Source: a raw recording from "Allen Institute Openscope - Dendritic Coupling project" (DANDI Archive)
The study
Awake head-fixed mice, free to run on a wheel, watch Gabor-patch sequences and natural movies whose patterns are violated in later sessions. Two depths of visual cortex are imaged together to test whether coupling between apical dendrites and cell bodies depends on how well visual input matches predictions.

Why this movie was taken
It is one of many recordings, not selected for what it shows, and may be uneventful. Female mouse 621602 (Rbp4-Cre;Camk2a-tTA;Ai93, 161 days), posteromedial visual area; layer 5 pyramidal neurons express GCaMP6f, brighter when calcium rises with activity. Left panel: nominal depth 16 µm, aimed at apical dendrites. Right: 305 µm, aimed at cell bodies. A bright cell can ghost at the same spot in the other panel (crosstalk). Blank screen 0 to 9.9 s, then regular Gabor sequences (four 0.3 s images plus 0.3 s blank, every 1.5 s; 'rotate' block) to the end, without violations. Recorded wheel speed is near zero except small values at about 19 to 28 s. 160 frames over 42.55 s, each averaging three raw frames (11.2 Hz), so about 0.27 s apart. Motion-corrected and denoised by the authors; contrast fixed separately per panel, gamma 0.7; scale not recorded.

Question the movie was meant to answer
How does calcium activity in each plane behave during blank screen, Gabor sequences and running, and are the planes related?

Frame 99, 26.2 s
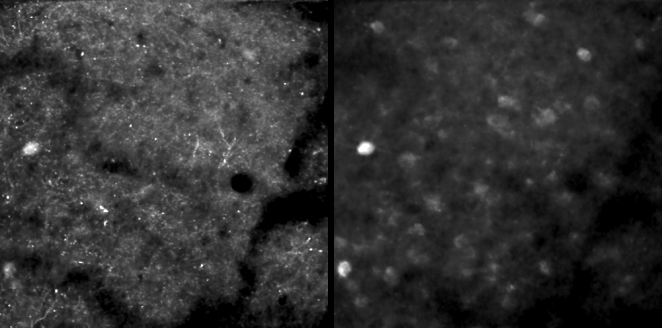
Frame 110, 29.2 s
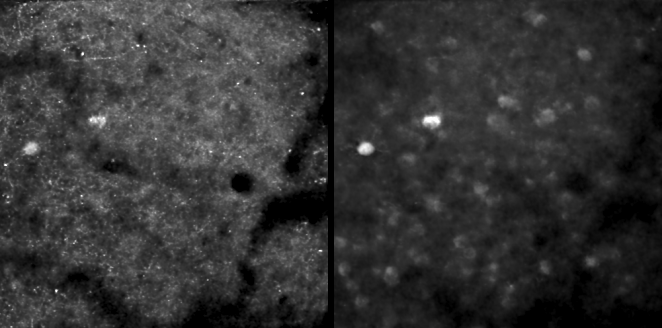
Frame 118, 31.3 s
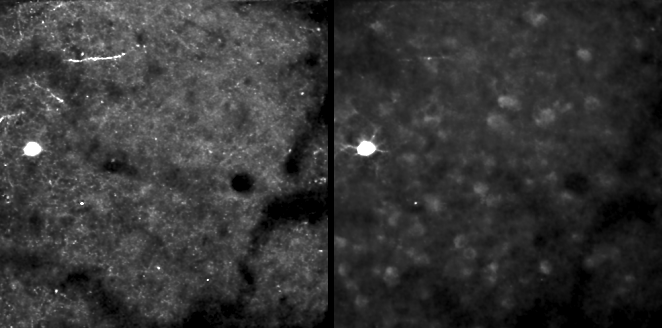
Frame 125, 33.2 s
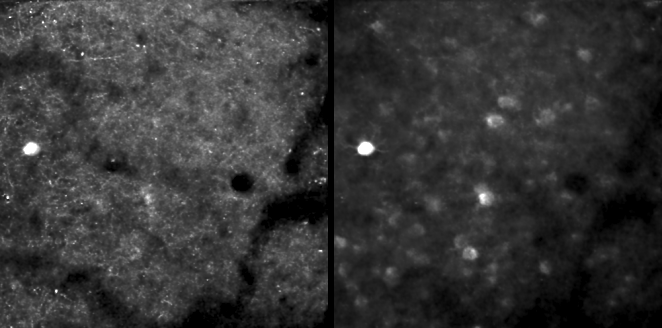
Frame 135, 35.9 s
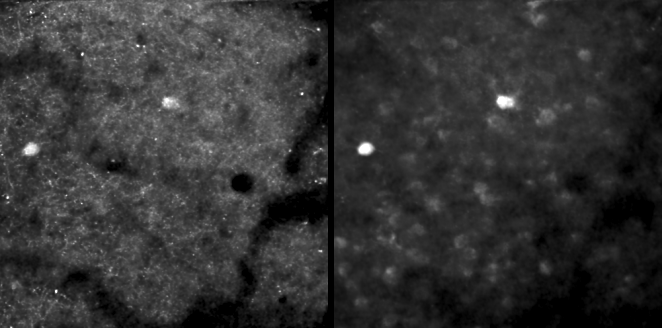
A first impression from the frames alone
A point-like deep structure flares with the long tuft branch and may be a cross-cut trunk or axon. The notes do not mention this punctum. It is faint at 30.2 s, sharply bright at 31.3 to 31.6 s, and faint again by 32.6 to 33.2 s. That resembles the long tuft branch (weak, then strong, then fading) and the second burst of the brightest soma. A vertical apical trunk cut across would look like a compact spot. If it is a trunk, it could belong to a neuron whose soma lies below the imaged plane, which would give the tuft branch a different parent from the bright soma. It could also be a bouton or oblique dendrite of the bright cell itself, or superficial crosstalk. Any of the first three would help with the missing soma-to-tuft link. Its identity is a guess.

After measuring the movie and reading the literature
Deep bright dot may be a surface ghost
A tiny dot that flashes in the deep image lies under a bright flashing dot in the surface image, so leakage between the two pictures is the likeliest cause, but it is too bright for the leak rate measured nearby and a real deep fibre cannot be ruled out.

Could a tiny flashing dot in the deep plane be a vertical trunk or axon that links a bright tuft branch to its cell body? The dot is there. It rises from about frame 110, peaks at frame 118 and fades by about frame 126. Over the movie it follows the long superficial branch and the bright soma's processes, each at r 0.95, but this rests on one flare: outside frames 112-130 the values are 0.34 and 0.73.

Tests that are missing come first. Raw unclipped data, a regression of the superficial signal and a z-stack are needed to name the source, and none was available.

The first reader said that a superficial punctum with the same position and time course would refute the idea. The position is matched: a sharp superficial dot lies within about 0.65 px, clipped by the display at the peak. The time course is only partly matched (r 0.72), because the superficial dot is also bright at frames 91-100 with little deep signal.

Leakage between the planes is real here. With the target, the branch and soma-like places removed, 18 of 18 superficial spots of five or more clipped pixels print above their surroundings in the deep panel. Of 11 other small strong deep puncta, 10 sit on bright superficial spots. Leakage is therefore the leading explanation, at about 60%.

The amplitude speaks against leakage alone. The long branch leaks at 0.09-0.15, while the punctum's unclipped pixels show 0.40-0.48 in the flare. At equal clipped area its deep signal is 6-7 times larger in frames 117 and 119 than in frame 95, more than for the four other puncta compared at that area. Each displayed frame averages three raw frames of denoised data, shrunk and clipped. Clipping and denoising could distort this ratio, and half-pixel misalignment could affect the unclipped edge pixels; averaging alone would not create a dot lasting about 15 frames. A real deep contribution keeps about 30%.

The superficial dot rises with the bright soma at frames 91, 95, 114 and 118, whereas the branch responds mainly at 118. This could fit loss of weaker events on the way to the tuft (PMC6974354), but shared timing in 42 seconds does not establish one cell. The nearest report opened, PMC12956299, describes leakage between multiplexed channels on another microscope, and the record warns of it. The dot should not be used as a soma-to-tuft link until the superficial signal has been regressed out.

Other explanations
(a) A real deep process (trunk, oblique, axon or bouton) adds to or dominates the signal, with a superficial punctum above it: about 30%. For: deep/superficial ratio 3-4 times the branch leak rate and rising in the flare; correlation with the bright soma's processes 0.95, and 0.73 outside the flare. Against: alignment within about 0.65 px across a nominal 290 um, and 10 of 11 other small deep puncta are also aligned. Which kind of process was not tested.
(b) Deep punctum ghosting upward as the whole story: about 3%. For: somata ghost upward, deep/superficial slope 1.8-2.3. Against: superficial exceeds deep in unclipped pixels, and is bright at frames 91-100 with little deep signal.
(c) Denoiser, clipping or two adjacent superficial sources distort the ratio: this is how the leading explanation would survive. For: superficial centroid x moves from about 81.1 to 81.5 between episodes. Untested.
(d) Noise or motion alone: unlikely, smooth rise and decay.

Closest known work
PMC12956299 (opened, passages) is the nearest: multiplexed two-photon mesoscope with leakage between channels; advises checking each sample by correlating overlapping ROIs. Same: leakage between simultaneous planes. Differs: other microscope; tuft-punctum ghosts not described in the passages read. What is left as new is only this local example, not a new phenomenon.
PMC6974354 (opened): layer 5 soma, trunk and tuft transients are highly coupled and attenuate toward the tuft. Same: could account for branches following only the strongest soma event. Differs: V1, GCaMP6s, reconstructed cells.
PMC10860604 (opened): related stimuli, V1 somata and apical dendrites; no such case in the passages read.
PMC11640578 (opened by keyword): no match for crosstalk. PMC10192216: search result only.

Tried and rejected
My first forward test included deep somata, the target and the branch; it was rerun without them. The branch hotspot at (94,58) was dropped as a clean positive control because it also flares at frame 146 beside an active deep soma. The match of its clipped-area curve to the target's was weaker than I first wrote: 467 against 494 at 3-4 px but 792 against 1680 at 8 or more. Hidden superficial peak at frame 118 not recoverable (fit hit its bound of 30000). Sub-pixel offset uninformative: another punctum was offset by 0.7 px. A single leak coefficient does not fit. The pixel-wise ratio list was dominated by somata.

